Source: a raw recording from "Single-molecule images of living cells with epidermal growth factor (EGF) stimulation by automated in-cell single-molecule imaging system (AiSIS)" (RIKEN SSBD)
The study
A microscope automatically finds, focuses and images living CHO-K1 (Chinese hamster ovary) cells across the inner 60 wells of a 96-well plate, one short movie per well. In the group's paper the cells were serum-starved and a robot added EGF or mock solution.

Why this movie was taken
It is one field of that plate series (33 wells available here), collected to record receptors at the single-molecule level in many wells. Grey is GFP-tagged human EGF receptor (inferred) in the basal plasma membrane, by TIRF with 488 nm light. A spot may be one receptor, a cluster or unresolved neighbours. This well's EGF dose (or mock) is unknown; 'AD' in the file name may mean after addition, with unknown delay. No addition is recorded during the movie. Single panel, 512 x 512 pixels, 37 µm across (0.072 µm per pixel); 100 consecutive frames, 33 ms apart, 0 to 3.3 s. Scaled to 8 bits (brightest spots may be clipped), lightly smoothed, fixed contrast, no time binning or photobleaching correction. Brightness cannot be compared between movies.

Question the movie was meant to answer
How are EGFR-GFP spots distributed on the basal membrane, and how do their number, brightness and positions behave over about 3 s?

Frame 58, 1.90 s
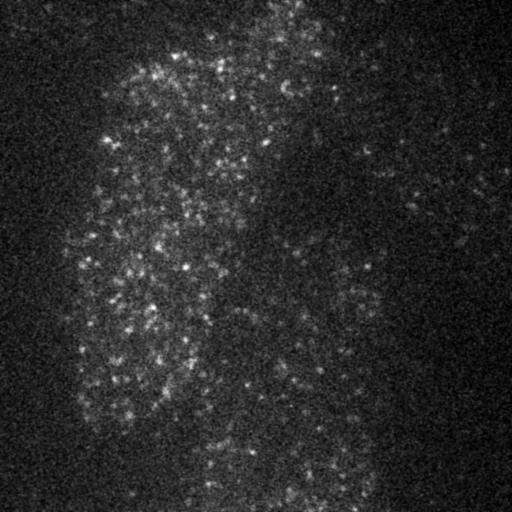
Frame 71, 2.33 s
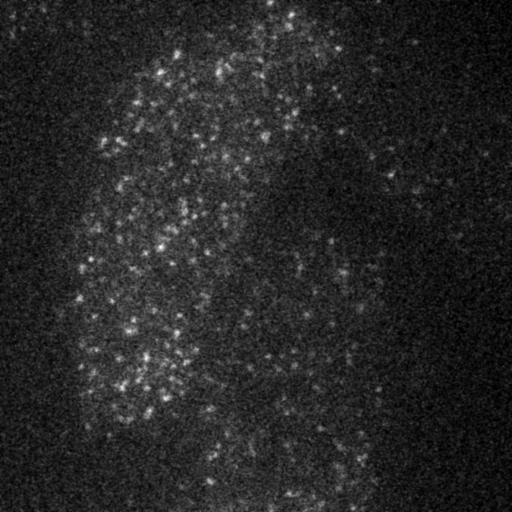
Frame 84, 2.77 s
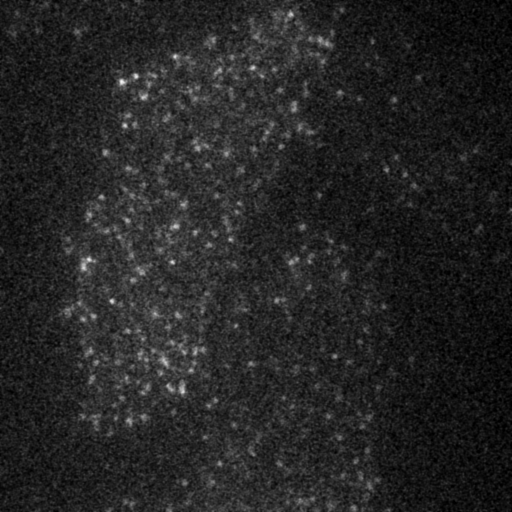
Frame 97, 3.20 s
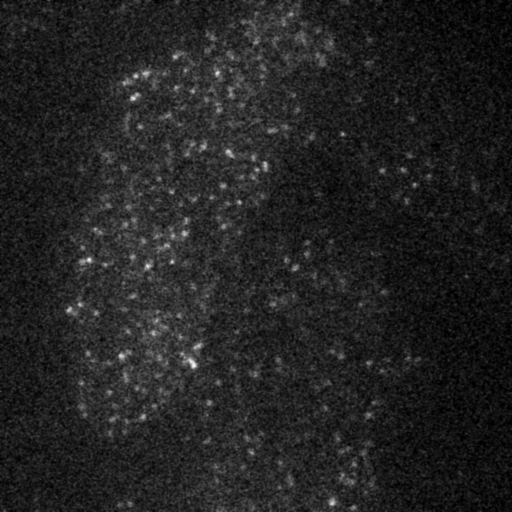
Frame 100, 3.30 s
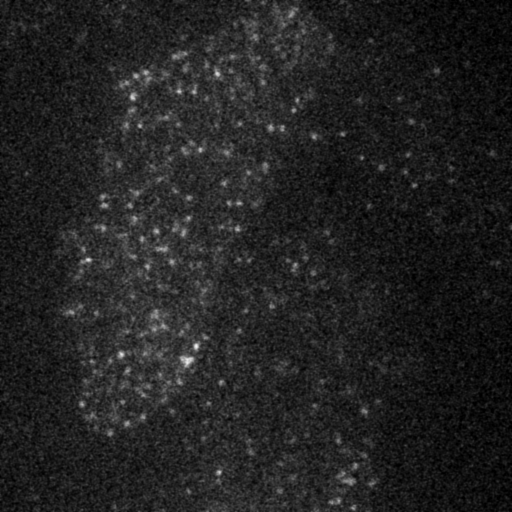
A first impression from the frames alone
Abrupt bright, shape-changing EGFR signal at the lower inner margin. Seen: no comparable bright spot at 2.90 s, then a very bright compact spot by 3.00 s, a short streak at 3.10-3.20 s, and a lobed patch at 3.30 s. It is the brightest feature late in the movie. The notes find a gain of at least two or three ordinary spots with no matching nearby loss. Inference: a receptor-carrying vesicle or tubule may have come up to or fused with the basal membrane, receptors may have converged, or a membrane flap may have moved toward the glass. A streak a few frames after a point source would suit fusion followed by spreading, but the late re-compaction argues against simple fusion.

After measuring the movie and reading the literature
Receptor patch brightens near cell edge, cause unresolved
In one cell of one movie a patch of growth-factor receptor worth about four ordinary spots brightens in place over about 0.2 s; the same place held a similar patch about 1.6 s earlier, and the movie cannot tell gathering receptors from a vesicle or a fold of membrane.

Tests that failed or could not be run come first. Linking did not find receptors arriving at the site: one main track brightens nearly in place from frame 85 to 100, and the only other track inside lasts two frames. The fall in surrounding signal, which I had first read as matching the gain, is ordinary for this cell (10th to 40th percentile) and core and ring changes are essentially uncorrelated. No other well, membrane dye, pH-sensitive tag or axial measure was available.

What is seen is one event in one cell. Signal within 0.58 µm of a point near the lower inner margin about doubles between frames 88 and 90 and persists to the end, passing from spot to streak to lobed patch. It is the largest gain after frame 60 but 5th of 442 in the movie. It is worth two ordinary spots at first and about four later. It starts as a weak spot at frame 84-85, so the onset is less abrupt than skipped-frame stills suggest. The same place held a patch of equal strength at frames 39-48, also lobed and then streaked.

The cause is untested. Accumulation of receptors already in the membrane is my leading reading at about 40%, because the parts are spot-sized and EGFR is known to immobilise and cluster. A docked or cargo-retaining vesicle, about 25%, fits in-place growth at least as well. A membrane fold is open, because TIRF cannot separate more receptor from membrane closer to the glass. Fusion followed by free spreading is disfavoured: the peak keeps 0.83 of its height, against medians of 0.54-0.64 for injected molecules at D=0.05-0.11 µm²/s. It is not fully excluded, since two molecules at D=0.05 span 0.52-0.89. Random-diffusion simulations disagree on whether chance suffices.

Recurrence at the site is only suggestive. Of two late strong places one had earlier episodes, in 3 of 8 windows; about 4% of random cell pixels do as well, and I chose the site after seeing it.

The nearest opened paper, PMC4648588, already shows EGFR aggregating at immobile sites in coated pits, and the group's own paper reports EGFR clustering as population averages. What is left is a single unreplicated site. Every-frame tracking of the other wells, scored against margin-matched random positions, would show whether such sites recur.

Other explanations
1) Docked, slowly approaching or cargo-retaining vesicle or tubule, about 25%. For: brightens in place, no incoming spots, no significant nearby loss, bending streak, earlier occupancy, little decay. Against: size is only a few spot units; no marker; repeated same-site fusion (PMC4217495) was reported in mature neurons and not in heterologous cells.
2) Membrane fold, flap or margin movement, about 15%. For: 10-14 px from the mask edge; curved streak at f44-49. Against: the surrounding area does not brighten. Edge tracing was too noisy to decide.
3) Fusion with free spreading, about 7%. The late/early peak ratio is 0.83. Injected controls: four molecules give 0.54 (5-95%: 0.40-0.79) at D=0.11 µm²/s and 0.64 (0.47-0.74) at D=0.05; two molecules give 0.60 (0.51-0.79) and 0.64 (0.52-0.89). So D=0.11 is disfavoured, but D=0.05 with two units is not excluded. D=0.01 fits (0.82-0.88). My earlier statement that published mobilities are excluded was too strong.
4) GFP blinking, chance overlap or mixtures, about 13%.

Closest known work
Nearest: PMC4648588 (opened in passages), EGFR alternating between free, confined and immobile states and aggregating in clathrin-coated pits without needing ligand. Same: local EGFR accumulation on a seconds scale. Differs: it has tracks and a pit marker; here neither. PMC6076334 (opened in passages): same group, cells and label; averages only. PMC11548882 (opened in passages): transient EGFR visits to PI(4,5)P2 nanodomains. PMC10250379 (opened in passages): recurrent cluster hotspots, for syntaxin-1A and Munc18-1. PMC4217495 (opened in passages): repeated receptor exocytosis at one site, in neurons. PMC5525284 (opened in passages): TIRF fusion model with diffusing and retained cargo. PMC10170156 (abstract only): EGFR confinement in tetraspanin nanodomains. Left as new: only one unreplicated site holding two similar patches within 3.3 s.

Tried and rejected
My own claim that nearby loss balances the gain: withdrawn after the whole-cell null. My claim that separate spots converge: unsupported by linking. Strong exclusion of fusion at D=0.05: withdrawn for the two-unit case. First simulation: brightness tail too heavy; recalibrated. First hotspot score: biased by dark pixels outside the cell; replaced. Edge tracing: inconclusive. Excerpting and processing: the still sheet skipped frames, which made the onset look more abrupt than it is; clipping touches f90, 91, 95 and 96 near the site and slightly lowers those peaks; sigma 0.8 px smoothing and fixed contrast cannot create a patch lasting 11 frames; there is no time averaging in the file. TIRF projection cannot separate more molecules from membrane nearer the glass, so a fold could produce it.

